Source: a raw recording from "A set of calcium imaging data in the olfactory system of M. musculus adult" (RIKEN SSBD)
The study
The authors use in vivo two-photon GCaMP imaging in adult mice, from sensory neurons in the nose to mitral/tufted cells in the olfactory bulb, to compare activity during nasal airflow and during odors at several dilutions.

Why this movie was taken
It is one trial of a concentration series that also includes guaiacol-mixture and blank (no odor) trials. The mouse is alive and tracheotomized, with artificial sniffing, one cycle per 0.6 s (inferred). Mitral/tufted cells express GCaMP3 (brighter when calcium rises); the signal is inferred to be from their dendrites in glomeruli. Odor: a mixture containing acetophenone, 1:900 (read from the file label; proportions unknown). Stimulus times are not recorded; onset at about 55 s is inferred from sampled trials of the series, and the end is unknown. Both panels show the same 509 x 24 µm strip. Top: fluorescence (gray). Bottom: dF/F against the mean of 48-53 s, blurred: black no change, red +30%, yellow +80%, white +150% or more, blue -25%, cyan -50%. 207 frames, 0.106 s apart, each the mean of 3 scans, cover 48.0-69.8 s of a 73 s recording. Motion and bleaching are not corrected, so movement or focus drift can also change the colors.

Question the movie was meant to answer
Does fluorescence along the strip change around the inferred odor time or with the sniff cycle, and if so where, when and in which direction?

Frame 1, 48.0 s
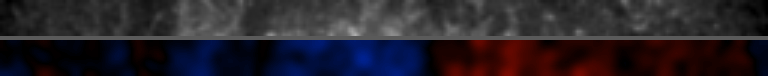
Mitral and tufted cells are the output neurons of the olfactory bulb. Each usually sends one apical dendrite into one glomerulus, where axons of sensory neurons sharing a single odorant receptor excite it, while periglomerular and other local interneurons inhibit it. In other work, airflow alone can drive these inputs, because sensory neurons respond to pressure changes in the nose [PMC8007577], so bulb activity can follow the sniff without odor. Here a pump draws air through the nose, probably every 0.6 s, and GCaMP3 reports dendritic calcium. The trial asks how an acetophenone-containing mixture, expected near 55 s, changes that ongoing activity.

At 48.0 s the network is in its presumed odor-free state, and it is not uniform. The mottled neuropil has brighter patches that are probably glomerular dendritic tufts. The brightest one, near mid-strip, and a second bright patch on one side of it sit about 5-10% below their own 48-53 s mean, whereas the dimmer neuropil on its other side sits about 5-10% above. This may mean that neighbouring glomeruli occupy different phases of the sniff cycle, some excited while others are inhibited or recovering. One frame cannot show rhythm, and a slight tissue shift or slow drift could give the same split.

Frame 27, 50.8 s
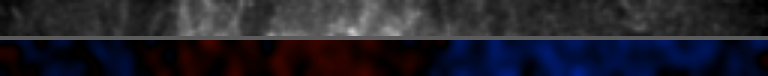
Before any expected odor, the mitral/tufted dendrites rise and fall with every sniff, in neighbouring territories that peak at different times. The bright glomerular neuropil peaks about 8% above its mean at 48.2, 48.9, 49.5, 50.0 and 50.7 s and falls about 5% below it between, so five cycles pass in 2.8 s. The dimmer neuropil beside it peaks at 48.6, 49.2, 49.8 and 50.4 s, roughly 0.2 s ahead. At 50.8 s the bright neuropil is just past a peak while the dim one is about 5% low.

This spacing fits a 0.6 s sniff. Probably airflow drives both inputs, with glomerulus-specific receptor input and local inhibition setting the delay. The separate bright patch on the other side cycles with the bright neuropil, so distant tufts can share a phase that a closer neighbour lacks.

The regular reversals rule out slow drift. The fixed boundary and opposite states argue against whole-field motion, though rhythmic focus shifts remain possible.

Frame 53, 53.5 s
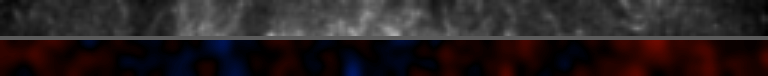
The mitral/tufted dendrites keep cycling before the expected odor, and the order repeats. The brighter glomerular neuropil peaks 4-7% above its mean at 51.3, 51.8, 52.5 and 53.0 s, each time about 0.2 s after its dim neighbour. Within each territory the whole width peaks together, and the timing changes abruptly at the border between them. That is what separate glomeruli should do if each receives one receptor's airflow-driven input with its own delay, shaped by local inhibition.

The separate bright patch beyond a dark gap rises and falls with the bright neuropil. The far end past it swings by only 1-2%, roughly with the dim territory, so it either receives little airflow input or answers it weakly.

The tissue does not shift measurably sideways with the sniff, and two sharply bordered phases are hard to produce by focus change, so most of the swing is probably calcium. Swings stay within about 10% of the mean, with no sustained change to suggest odor.

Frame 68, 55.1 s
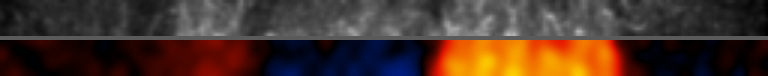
Odor-evoked excitation has probably reached one glomerulus. Until 54.8 s the network kept its sniff rhythm, with bright neuropil and dim neighbour alternating within about 10% of their means. At 54.9 s the dim neighbour was in its usual trough; by 55.1 s its inner part, about 120 µm wide, stands 40-70% up, so the first odor effect rides on the upswing that airflow was due to give. Its dendritic processes brighten in place with sharp borders, so focus drift is an unlikely cause.

That timing fits the inferred onset. Probably sensory axons sharing a receptor sensitive to a mixture component released glutamate together, depolarizing the tuft and letting calcium in. Mouse glomeruli are typically under 100 µm across [PMC12686850], so this is one large glomerulus or perhaps two responding together.

Tissue beyond it stays near its mean, so the "dim territory" in earlier notes contains at least two units that share an airflow rhythm but differ in odor tuning. The adjacent bright neuropil is low, but it was lower at 54.0 and 54.6 s, so this need not be odor-driven inhibition. A separate bright patch farther away is raised by about 12% where its rhythm predicts a low, possibly a weak response.

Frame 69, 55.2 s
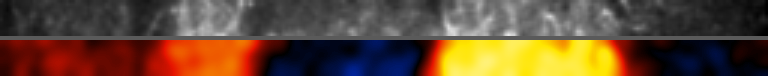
A second glomerulus has now joined the odor response, and a third stretch is starting, so the mixture is exciting several separate sets of mitral/tufted dendrites. The separate bright patch, about 60 µm wide, jumps from about 12% to 40-50% above its mean within one 0.1 s frame. This exceeds its earlier sniff-linked swings and makes the weak response suspected at 55.1 s convincing. The first glomerulus climbs further, to about 70-105%, within almost the same borders.

The second thus trails by about one frame. Its receptor neurons may be less sensitive to the mixture or meet it later in the nose, or local inhibition may delay its tuft; GCaMP3 is too slow to separate these.

The far end beyond the second glomerulus rises to about 14%. Airflow moved it by only a few percent, so this too is probably the start of a response. The bright neuropil between the two glomeruli stays slightly low, as it does in every sniff trough, so odor-driven inhibition is still not shown. Opposite states in neighbouring tissue argue against a uniform focus shift.

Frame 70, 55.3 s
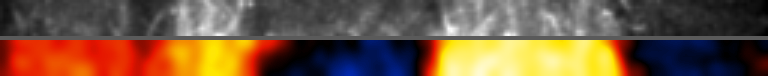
A third stretch of mitral/tufted dendrites is now clearly responding, so the odor is recruiting the strip in steps rather than all at once. The far end beyond the second glomerulus, about 80-90 µm wide, climbs from about 14% to 30-45% above its mean in one frame. Its fairly even rise argues against glow scattered from the second glomerulus, which should fade with distance; it is probably a separate glomerulus with weaker or later receptor input. Its specificity is uncertain: the series' no-odor trial gives a later, weaker rise in the same stretch, to about 20%, perhaps from residual odor in the airstream.

The second glomerulus strengthens to about 60-80%, while the first gains less than before, reaching about 85-130% within unchanged borders. Its receptor drive may be levelling off as local inhibition builds, or GCaMP3 may be blunting the rise.

The intervening neuropil and the tissue beyond the first glomerulus stay slightly low. Suppression there is possible, but these dips remain within sniff-linked swings.

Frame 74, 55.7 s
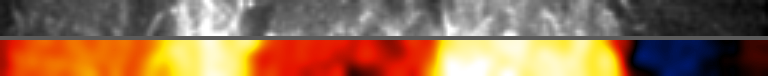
Mitral/tufted dendrites between the two strong glomeruli have now switched from slight suppression to excitation. Their neuropil skips the airflow upswing due near 55.4 s, staying 2-4% below its mean through 55.5 s, then edges up at 55.6 s and reaches about 20-35% at 55.7 s across nearly its whole width. This is about three times its largest airflow peak, and the 0.6 s rhythm predicts a low now, so the odor has probably both driven it and changed its timing. The rise comes about 0.6 s after the first glomerulus responded, so a second sniff may have delivered enough odor, or early local inhibition may have relaxed. Its even spread argues against scattered light from the neighbours.

The second glomerulus climbs to about 100-135%, matching the first, which levels off near 125%. The far end pauses near 50% after 55.4 s. Beyond the first glomerulus, dendrites stay 5-10% low even when airflow should raise them, making odor-linked inhibition more plausible than before, though unproven.

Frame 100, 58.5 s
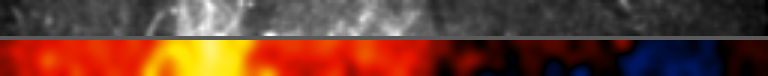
The glomeruli now part in time: the first to respond shuts down sniff by sniff while the others keep pulsing. Its dendrites hold near 110-125% until 56.3 s, fall to about 65% by 56.7 s, then give ever smaller pulses, about 73, 40 and 15% at 56.8, 57.4 and 58.1 s, before nearing baseline at 58.5 s. The second glomerulus instead swings each 0.6 s between about 75-95% and 105-125%. Focus loss or bleaching should not spare it, and odor is evidently still arriving, so adaptation of one receptor's neurons, presynaptic inhibition of their terminals or periglomerular inhibition is likelier.

Dendrites between them also pulse with every sniff. Their peaks grow from 40% at 55.8 s to nearly 70% at 57.0 s and ease to about 60%, falling back to 25-35% between. They now peak about 0.2 s earlier in the cycle than before odor. Their growth as the first glomerulus fades fits, but does not prove, release from lateral inhibition. The far end passes a peak near 67% at 56.0 s and weakens to 20-30%.

Beyond the first glomerulus the airflow rhythm persists, but it swings between about -8% and the mean. Odor-linked suppression is possible, although slow drift remains possible.

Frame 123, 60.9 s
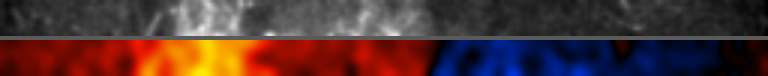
The first glomerulus to respond has passed through baseline into suppression, while its neighbours stay excited. From about 59.0 s its dendrites sit below their mean, by about 8% at 60.9 s, and show almost no trace of the upswing that airflow produced earlier. Local inhibition outlasting the response, or adapted receptor neurons giving less airflow drive, could do this. Dendrites beyond it still rise and fall with every sniff, between about -8% and the mean, so airflow continues and the silence is local.

The second glomerulus pulses between about 65-75% and 95-105% until 60.7 s, then drops to about 65%; the far end fades from roughly 25% to 15%.

The intervening dendrites pulse on their raised level, reaching 50-60% at 58.8, 59.4, 60.0 and 60.6 s and falling to about 25% between. These peaks come about 0.2 s, a third of a cycle, earlier than their pre-odor phase would predict. The tissue beyond the first glomerulus stays within about 0.1 s of its own earlier timing, so the shift is not a wrong sniff period. Odor drive probably reaches these tufts sooner in each sniff than airflow drive did. The last trough, about 17%, is deeper than before, so this excitation may be waning too.

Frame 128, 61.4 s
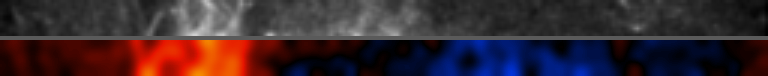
The mixture-evoked excitation is now collapsing across the strip. The dendrites between the two strong glomeruli, still about 20% up at 61.0 s, skip the pulse due near 61.2 s and slide to their mean by 61.4 s. The second glomerulus holds at 60-65% until 61.2 s with only a slight pulse, then drops to about 40%, and the far end fades to about 8%. A simultaneous loss of the sniff pulses and of the raised level in three units suggests odor clearing from the nose, though adaptation could contribute, with GCaMP3 decay slowing the fall.

Beyond the first glomerulus, dendrites rise to about 5% above their mean at 61.2 s and dip again. Their rhythm never stopped, but its level has climbed back from roughly 4% below the mean as the odor response wanes, which suggests a mild suppression tied to the odor rather than bleaching or steady drift. The first glomerulus stays about 10% low, without an upswing, up to a sharp border, so its suppression is probably local, from inhibition or receptor adaptation.

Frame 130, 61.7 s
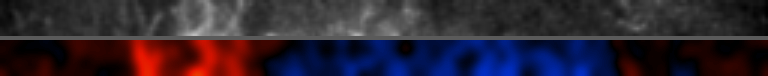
The longest-lasting response is now failing, and excitation persists mainly in the second glomerulus and the thin processes at its outer edge. Its dendrites fall from about 40% to 10-28% above their mean in 0.2 s, roughly halving, at the pace the fall began with at 61.4 s. Decay times near 0.2 s have been measured for GCaMP3 in heart cells [PMC4630588], so a switched-off input followed by indicator decay could suffice, without a focus shift. The loss is uneven, perhaps because different dendrites or synapses retain input.

The intervening dendrites cross from their mean to about 5-10% below it, with no pulse where their odor-period rhythm would have placed the next ones. Their sniff drive has therefore failed together with the odor response, or inhibition now masks it. The far end nears baseline.

The first glomerulus stays about 10% low. Tissue beyond it dips, then edges above its mean at 61.7 s, as airflow predicts, arguing against uniform dimming.

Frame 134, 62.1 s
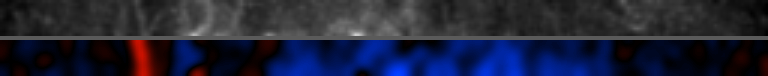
The second glomerulus has now lost almost all its odor-evoked excitation. Most of its dendrites fall from about 10-15% above their mean to baseline in 0.4 s, and a central pocket sinks slightly below it from 61.9 s. The far end also settles at baseline, in keeping with odor clearance or adaptation.

Just outside the glomerulus one thin process stays clearly raised, about 20% or more. It crosses the dark gap next to the oblique process and slants the opposite way; before odor it could not be told from its surroundings. The oblique process and the dendrites around it have not moved, so this is probably a single dendrite whose calcium outlasts the response, unmasked as its neighbours dim.

The intervening dendrites stay 5-15% low with no upswing, so inhibition or weakened airflow drive probably outlasts the odor response there, as in the first glomerulus. Beyond that glomerulus, dendrites peak about 5% up at 61.8-61.9 s, roughly 0.6 s after their last peak, then dip. Airflow therefore still reaches the nose, while the sharp border favors local suppression over uniform dimming.

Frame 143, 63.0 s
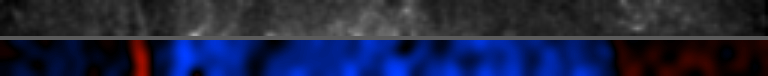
The second glomerulus now follows the first from excitation into suppression. Its mitral/tufted dendrites slip from about 5% below their mean at 62.2 s to 11% below by 62.5 s, then to about 15% below by 63.0 s, deeper than any airflow trough before odor and without a visible sniff pulse. Calcium clearing after the odor would only restore the earlier level, so the ongoing airflow drive has probably been lost. Adapted receptor neurons could do this, or periglomerular or presynaptic inhibition; in other work suppressed mitral/tufted calcium usually comes with reduced glutamate input [PMC8059884], which favors a weaker input.

The first glomerulus and intervening dendrites stay about 12% low without a clear upswing. Beyond the sharp border, dendrites peak about 3% up at 62.4 and 63.0 s and dip between, extending the 0.6 s rhythm. Airflow input therefore persists there, and uniform bleaching does not fit.

The thin process in the dark gap stays nearly as bright while the oblique process beside it keeps its place, so lingering calcium in that one dendrite fits better than tissue movement.

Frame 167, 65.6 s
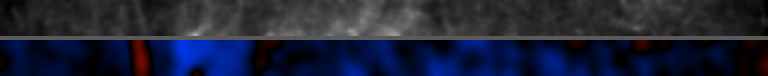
The suppressed glomeruli begin to recover unequally, and airflow responses return first to the one that responded first to the odor. Its dendrites stay about 10-13% low through 64.0 s with hardly a pulse, lift only to -8% at 64.2 s, then reach -3% at 64.7 s and their mean at 65.4 s, falling back to 6-8% low between and after. The tissue beyond the sharp border peaks at the same times and kept doing so throughout. Receptor drive or relief from inhibition is therefore probably returning within one or two sniffs, which argues against bleaching.

The intervening dendrites follow: after staying about 12% low, they rise to 5% low at 65.0 s and again at 65.6 s, dropping back between. Each rise comes about 0.2 s after that of the first glomerulus, as before odor.

The second glomerulus stays 15-20% low with only a faint pulse near 65.5 s. It was excited longest, so adaptation or local inhibition may last longer there. The thin process in the dark gap is still raised, fading slowly.

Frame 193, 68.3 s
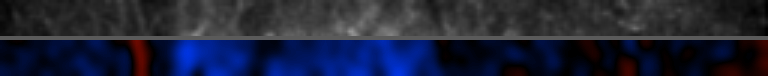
The airflow rhythm has largely returned in the first glomerulus and the intervening dendrites, in roughly its pre-odor order. The first glomerulus peaks at its mean or 2% above it at 65.9, 66.5, 67.2 and 67.7 s and dips about 5% between. The intervening dendrites peak about 0.2 s later each time, at 3% low near 65.7 s and 1% low near 66.9, 67.4 and 68.0 s, and fall to 10-12% low between, as at 68.3 s. Their peaks only reach the mean, so some inhibition, adaptation or drift probably remains.

The first glomerulus now peaks about 0.1 s ahead of the dendrites beyond it, although the two were nearly synchronous before odor. At 67.9 s the farther dendrites are still up while it is already slightly low. Reduced adaptation-prone input or faster inhibition could shorten its pulse.

The second glomerulus begins to pulse again in step with the intervening dendrites, from about 13-15% low to 6-9% low at 66.7 and 67.9 s. Its airflow input is therefore returning, at about half its pre-odor swing. The thin process in the dark gap remains slightly raised.

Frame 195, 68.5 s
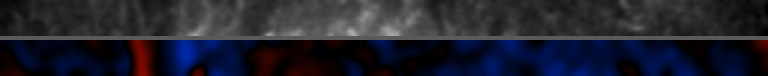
The intervening mitral/tufted dendrites make a clear airflow-linked upswing, just as the first glomerulus declines. In 0.2 s they climb from about 10% below their mean to around it, mostly in the last 0.1 s, and their bright processes brighten in place. The first glomerulus slips from near its mean to about 5% low, preserving the pre-odor order. Probably each sniff still delivers receptor input with a glomerulus-specific delay, shaped by local inhibition. Opposite changes argue against a uniform focus shift, though rhythmic tilt could contribute.

The half nearer the second glomerulus edges just above its mean while the other half only reaches it, so recovery may be uneven.

The second glomerulus rises in the same sniff, from about 14% low to 7% low, a returning airflow response. The part facing the intervening dendrites comes closer to its mean than the outer part, which stays about 10% low.

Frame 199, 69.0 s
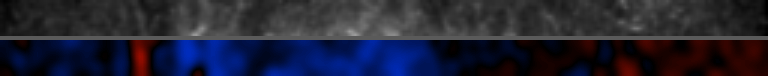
Airflow input is now turning over in sequence: the intervening dendrites finish one sniff response as the first glomerulus and then the tissue beyond it begin the next. The intervening dendrites peak slightly above their mean at 68.6 s, weaken by 68.7 s and fall to about 10% low by 69.0 s. With their low at 68.3 s, this traces one nearly continuous cycle of about 0.6 s, the same sniff period as before odor.

The first glomerulus recovers from about 5% low to its mean by 68.7 s, while dendrites beyond it stay 7-8% low, then reach about 3% up by 69.0 s. This lag of 0.1-0.2 s supports separate timing, probably from different receptor delays or local inhibition. The sharp, opposite changes argue against uniform focus drift, though not rhythmic tilt.

The second glomerulus slips back from 7% to about 12% low with the intervening dendrites, fitting a weak returning airflow input.

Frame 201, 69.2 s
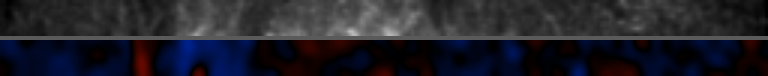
The next sniff has now excited the intervening mitral/tufted dendrites, while the first glomerulus and the tissue beyond it wind down. The intervening dendrites climb from about 10% below their mean at 69.0 s to roughly 4% below at 69.1 s and around it by 69.2 s, and their bright processes brighten in place. Their previous upswing came about 0.6 s earlier, so this is a second consecutive cycle at the expected sniff period.

Meanwhile the first glomerulus begins to slip below its mean, and dendrites beyond it fall from about 3% up to 2% low. Airflow-driven receptor input with glomerulus-specific delays remains the likely cause, though rhythmic tilt is not excluded.

The second glomerulus takes part in this sniff, rising from 12% low at 69.0 s to about 6% low at 69.1-69.2 s, slightly ahead of the intervening dendrites. Its airflow response is therefore back, but it is smaller than before odor and still centred below the mean.

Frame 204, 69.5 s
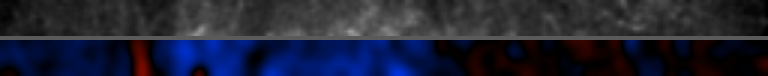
Airflow input passes through the strip in the same order once more. The first glomerulus's mitral/tufted dendrites rise from slightly low at 69.2 s to their mean at 69.3 s and about 2% above it at 69.4 s, much like its previous sniff peaks, so its airflow response is steady by now and somewhat smaller than before odor.

The intervening dendrites hold near their mean at 69.3 s, then fall to about 10% low by 69.5 s, about 0.6 s after their previous decline. Beyond the first glomerulus, dendrites dip at 69.3 s and recover later than it does, repeating their lag. The intervening fall matches the one in every pre-odor cycle, so it needs no focus change to explain it.

The second glomerulus slips from 7% to about 12% low, completing its own small cycle. Some 14 s after the inferred onset it again follows the sniff, yet about a lower level than before, so adaptation or inhibition there probably persists.

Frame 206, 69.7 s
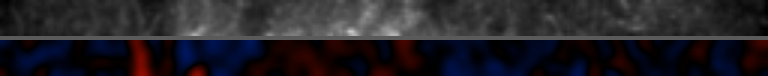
The intervening mitral/tufted dendrites respond to a third consecutive sniff, and the second glomerulus joins them. The intervening dendrites stay about 8% low at 69.6 s, then rise to about 2% above their mean by 69.7 s, about 0.6 s after their last upswing, with their bright processes brightening in place. The first glomerulus is already just past its peak, near its mean, keeping the pre-odor order.

The second glomerulus rises from about 12% to 3% low, its clearest upswing since the odor, and in step with the intervening dendrites as before odor. Airflow-driven receptor input is therefore probably returning there. The far end also edges toward its mean, by a few percent at most. So broad a rise in 0.1 s leaves rhythmic tilt or focus shift possible.

Airflow activity is thus restored across most of the strip after a staggered odor response, but the second glomerulus still swings about a level below its pre-odor mean.

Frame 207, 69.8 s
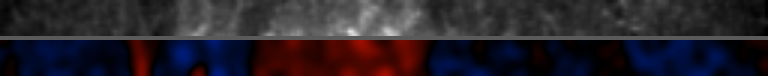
The intervening mitral/tufted dendrites now give their strongest airflow response since the odor. In 0.1 s they climb from about 2% to 9% above their mean across nearly their whole width, and their bright processes brighten in place. The two preceding upswings barely passed the mean, and this one equals the largest pre-odor peaks. Probably sniff-driven receptor input has largely recovered here, or local inhibition has eased, though one cycle may simply vary.

The first glomerulus is near its mean and the tissue beyond it about 5% low, keeping the pre-odor alternation. The rise stops at sharp borders on both sides, so a broad focus shift explains it poorly, although rhythmic tilt is not excluded.

The second glomerulus crested one frame earlier and is only starting down, at about 5% low, so it shared this sniff but from a depressed level. The far end stays about 3% low. Recovery along the strip therefore ends uneven, least complete in the glomerulus that the odor excited longest.

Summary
In each glomerulus, sensory axons sharing one receptor excite mitral/tufted dendrites while local interneurons restrain them. From 48.0 to 54.9 s dendritic calcium swung within about 10% of its mean at a 0.6 s period. The second glomerulus and the intervening dendrites peaked together, about 0.2 s after the first glomerulus and the tissue beyond it. At 55.1 s the first glomerulus rose 40-70%, the second clearly followed at 55.2 s, the far end at 55.2-55.3 s and the intervening dendrites at 55.7 s. Probably these units differ in receptor sensitivity, odor arrival or inhibition.

The first glomerulus reached about 125%, declined from 56.3 s and was below baseline by about 59 s. The second and the intervening dendrites pulsed with every sniff until about 60.7 s, then lost their excitation by 62.1 s. All three undershot by 10-20% and lost their airflow rhythm, while it continued throughout beyond the first glomerulus. The rhythm returned in the first glomerulus from about 64.6 s, in the intervening dendrites from 65.0 s and more weakly in the second from about 66 s.

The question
Yes, with limits. Fluorescence rises strongly in four neighbouring stretches between 55.1 and 55.7 s, while dendrites beyond the first glomerulus fall slightly. The series' blank trial shows no such rises: only a brief transient of about 15% near 55.3 s and a far-end rise to about 20%, so part of the far-end response may not be specific. Guaiacol-mixture trials also excite the first, intervening and far-end units strongly, but the second only to 20-40% on average, against about 95% here.

Sniff-linked change is clear in every cycle, and in the blank it runs unbroken for the whole trial, so its loss after odor is odor-linked. Tissue drift stays below about 1 µm and borders are sharp, so sideways motion does not explain the changes; small focus shifts or tilt are not fully excluded. Without stimulus or pump times, exact latency and the slight fall beyond the first glomerulus remain uncertain.

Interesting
1. The intervening dendrites change sniff phase during odor, peaking about a third of a cycle earlier, while tissue beyond the first glomerulus keeps nearly its own timing. Two guaiacol trials show the same shift and the blank does not. Odor drive may thus be read as timing against the airflow rhythm. Confidence is fairly high for the shift, low for its cause. Pump-triggered averaging and imaging of sensory terminals would show whether it arises in the nose or the bulb.

2. The first glomerulus shuts down within 3 s while its neighbours still receive odor, and does so in the guaiacol trials too. Receptor adaptation or presynaptic inhibition fits better than odor clearance. In other work glutamate input adapts during repeated inhalation and mitral/tufted suppression usually accompanies reduced input [PMC8059884]. Imaging glutamate release and blocking presynaptic GABA-B receptors would separate the two.

3. Strong excitation precedes loss of the airflow response. The second glomerulus, excited longest here, recovers least, and it barely undershoots in guaiacol trials that excite it less. Recent drive may set later airflow sensitivity; confidence is moderate. Varying odor duration would test it.

4. One thin process beside the second glomerulus stays bright for seconds after the odor, without moving. It appears after odor in guaiacol trials but not in the blank, so it is probably a dendrite with prolonged calcium rather than a tissue shift.

